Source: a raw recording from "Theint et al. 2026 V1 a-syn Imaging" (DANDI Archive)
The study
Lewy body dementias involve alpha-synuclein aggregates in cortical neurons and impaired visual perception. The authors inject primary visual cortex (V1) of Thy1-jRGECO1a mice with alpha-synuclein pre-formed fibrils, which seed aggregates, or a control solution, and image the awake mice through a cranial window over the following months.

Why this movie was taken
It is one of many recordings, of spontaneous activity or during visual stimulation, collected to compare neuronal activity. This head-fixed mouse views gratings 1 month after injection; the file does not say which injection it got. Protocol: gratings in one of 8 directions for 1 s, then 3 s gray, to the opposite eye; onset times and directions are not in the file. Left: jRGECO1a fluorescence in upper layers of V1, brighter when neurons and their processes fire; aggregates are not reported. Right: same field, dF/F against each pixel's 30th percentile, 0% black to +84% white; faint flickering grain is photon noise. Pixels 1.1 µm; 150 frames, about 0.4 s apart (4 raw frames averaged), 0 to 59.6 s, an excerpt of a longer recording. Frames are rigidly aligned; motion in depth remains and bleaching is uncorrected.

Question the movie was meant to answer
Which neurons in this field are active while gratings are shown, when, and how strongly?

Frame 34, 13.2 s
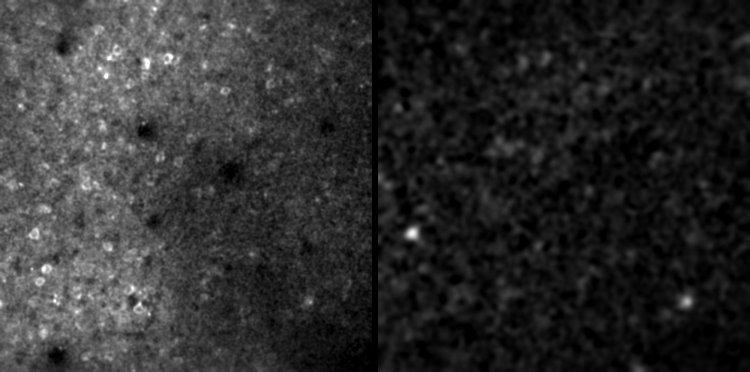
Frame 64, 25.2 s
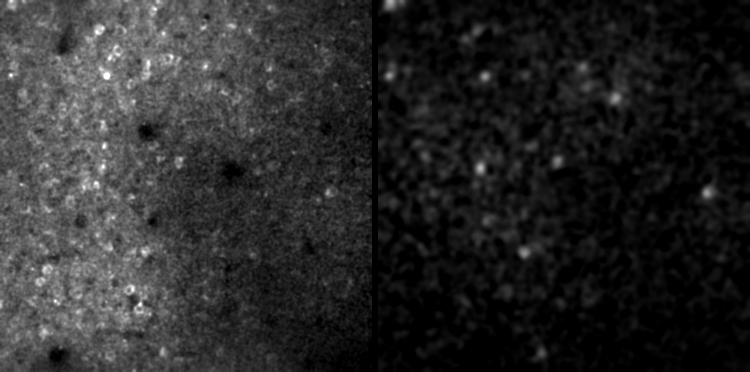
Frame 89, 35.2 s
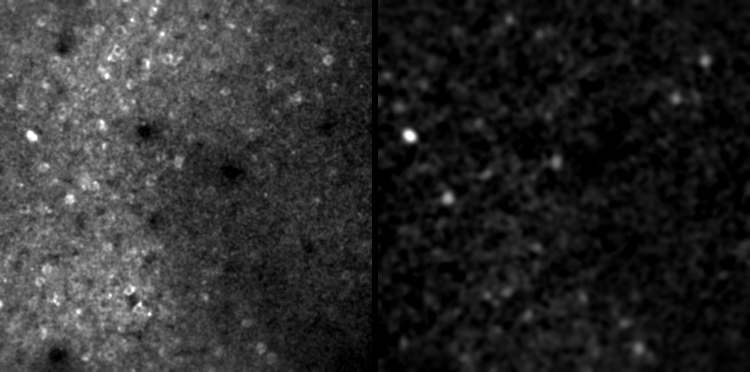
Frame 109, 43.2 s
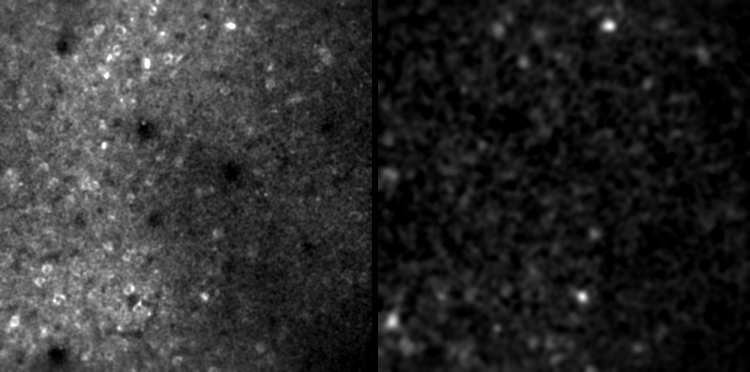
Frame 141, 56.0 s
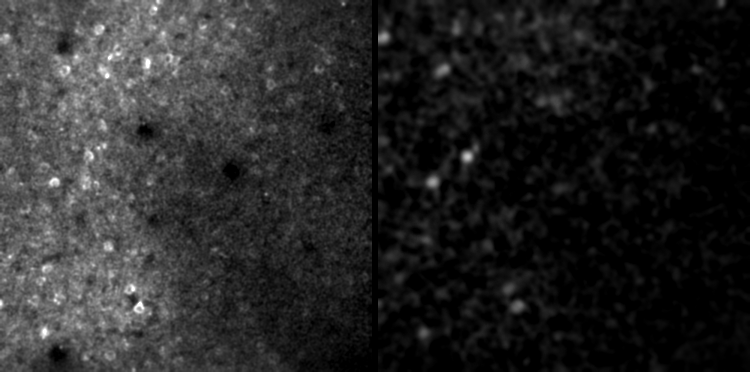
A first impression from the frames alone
A first-wave neuron leaves one-burst-per-cycle locking, splits into earlier and later firing, falls silent, then returns near its old phase. Seen: the kymograph shows this soma firing near 13.6, 17.6, 21.6 and 29.6 s, all at the same phase of a 4-s cycle. It then fires near 34.4, 36.8, 38.4, 40.8, 42.2 and 46.2 s. These later events fall about 0.8 s before and 0.6-0.8 s after the old phase, and the gaps shorten to roughly 1.5-2.5 s. It is nearly quiet for about 11 s, then fires again near 57.6 s, close to the old phase, with a second peak. The notes give the regular part and single later events, but not this change of pattern. Inference: a change in grating directions could recruit a different response component such as onset versus offset, or arousal or recurrent drive could have freed the cell from the stimulus.

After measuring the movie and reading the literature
Variable but stimulus-locked neuron, not an escaped one
In one minute of film, a mouse visual-cortex neuron said to break away from the 4-second grating rhythm did not do so measurably: all 39 of its strongly active frames lie in the same part of the cycle, while the strength and shape of its responses vary from one grating to the next for a reason the file cannot settle.

What could not be tested comes first: grating onsets, directions, pupil and running are not in the file, so no cause can be assigned. The question left is whether this one neuron leaves the 4-s rhythm, and I find no sound evidence that it does.

The first reader's firing times are right. One soma makes 14 transients of 0.3-0.9 dF/F over noise of about 0.07; its centroid is steady in 15 of 16 checked event frames and its neighbour has its own time course. Dips inside the 37.2/38.4 and 40.8/42.4 s pairs are about six noise SD deep.

Yet 39 of 39 strongly active frames, 17 of 17 of them after 32 s, lie at phase 0.4-2.8 s. The window was chosen after looking; corrected for that choice, locking holds over the whole movie (p=0.0007), while the late part alone is borderline (p=0.056; 0.006-0.16 by threshold). Vector strength gives late p=0.024, and early and late do not differ in strength (p=0.14) or phase (p=0.60). Early regularity was partly chosen: a peak at 4.8 s, and two cycles with no strong response. The silence is two missed cycles, adjacent by chance in 64% of orders.

The best control is the same soma before a black screen (16236239): active but not 4-s locked (p=0.32), 19 of 29 frames in the window, as chance predicts. It also has 3 of 9 gaps of 1.6 s there, so a pair alone does not prove an offset response.

Against my reading: both deep pairs are late, late locking is numerically weaker, and one late frame (36.4 s) precedes the early phase range. But 2 of 2 late gives p=0.2, and dips of at least 2 SD give 3 of 4 (p=0.059-0.23). I withdraw the point that this cell has the most two-peak cycles of 86: its activity alone predicts 3.2.

Processing could favour the claimed change. Averaging four raw frames hides short dips, and early bursts are clipped over up to 95% of the soma at 14.0 s, against 20% or less in the later pairs. The excerpt's cut may have made the early stretch look regular.

Grating-to-grating variation is ordinary for V1. In the nearest paper opened, jRGECO1a neurons follow 1-Hz grating modulation (PMC6181368), and response shape can change with running (PMC11289260). I put ordinary variation, cause unassigned, at about 78%. The source preprint could not be opened. Nothing new is established; interest is low.

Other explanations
(1) Arousal or running change at about 34-47 s altering response shape: about 9%. Untested. For: locomotion changes response shape in V1 (PMC11289260). Against: residual image motion unchanged there, a weak proxy.
(2) Intrinsic or recurrent bursts added to a locked response: about 9%. For: in darkness 3 of 9 gaps are 1.6 s. Against: 0 of 39 strong main-movie frames outside the window.
(3) True loss of stimulus locking: about 3%. For: numerically weaker late locking. Against: 17 of 17 late frames in the window; late vector-strength p=0.024.
(4) Neighbour, neuropil or motion artefact: about 1%. Against: centroid, neighbour trace and shifts.
Contributing: cycle fitted at 4.03-4.04 s (event fit interval 4.00-4.075) would shift late phases by up to about 0.4 s; it does not create pairs.

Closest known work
Nearest: PMC6181368 (passages opened): Thy1-jRGECO1a V1 neurons under 8-direction gratings, single trials plotted, most responsive cells modulated at the 1-Hz grating frequency, half-decay 110-180 ms. Same indicator and area; differs in anaesthesia and in not following phase in one cell over a minute.
PMC11289260 (passages opened): 1-s moving-dot stimuli; V1 neurons shift between transient and sustained responses with locomotion; only 22% of stationary responses had reliable shapes. Differs in spike recording and known running.
PMC4040453 (passages opened): two-photon grating responses, Fano factor 1.39; amplitude, not timing.
PMC9981605 (passages opened): gain changes with expectation.
PMC8643497 (not opened; abstract): cortical circuit dysfunction in alpha-synucleinopathy.
Left as new: nothing established; only an unproven clustering of two double-peaked cycles in one cell.

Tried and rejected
Neighbour, neuropil, motion, duplicate frames. Early-late change in strength, phase, centroid: none significant. Late clustering of dips: not significant.
Withdrawn: the cell's 3 two-peak cycles are the most of 86 cells, but it is also one of the two most active (13 peaks; the other has 2 such cycles), and 13 peaks dropped at random into 15 cycles would give 3.2. So the ranking is no evidence of a special cell.
Projection, averaging, excerpt: four raw frames are averaged, so dips shorter than about 0.4 s are hidden, and this could make early bursts look single. Display clipping affects up to 95% of the soma at 14.0 s, 64% at 29.6 s and 48% at 17.6 s, against 20% or less in the 37-42 s pairs; it can hide dips at the top of early bursts, and so favours an apparent early-to-late change. Baseline falls from 122 to 115 grey levels, too little to matter. The clip is 600 of 1500 raw frames; the apparent regular stretch may be an effect of where it was cut.
A check pair indices were off by one; a check replaces them. A fixed 8-direction order does not fit by eye.

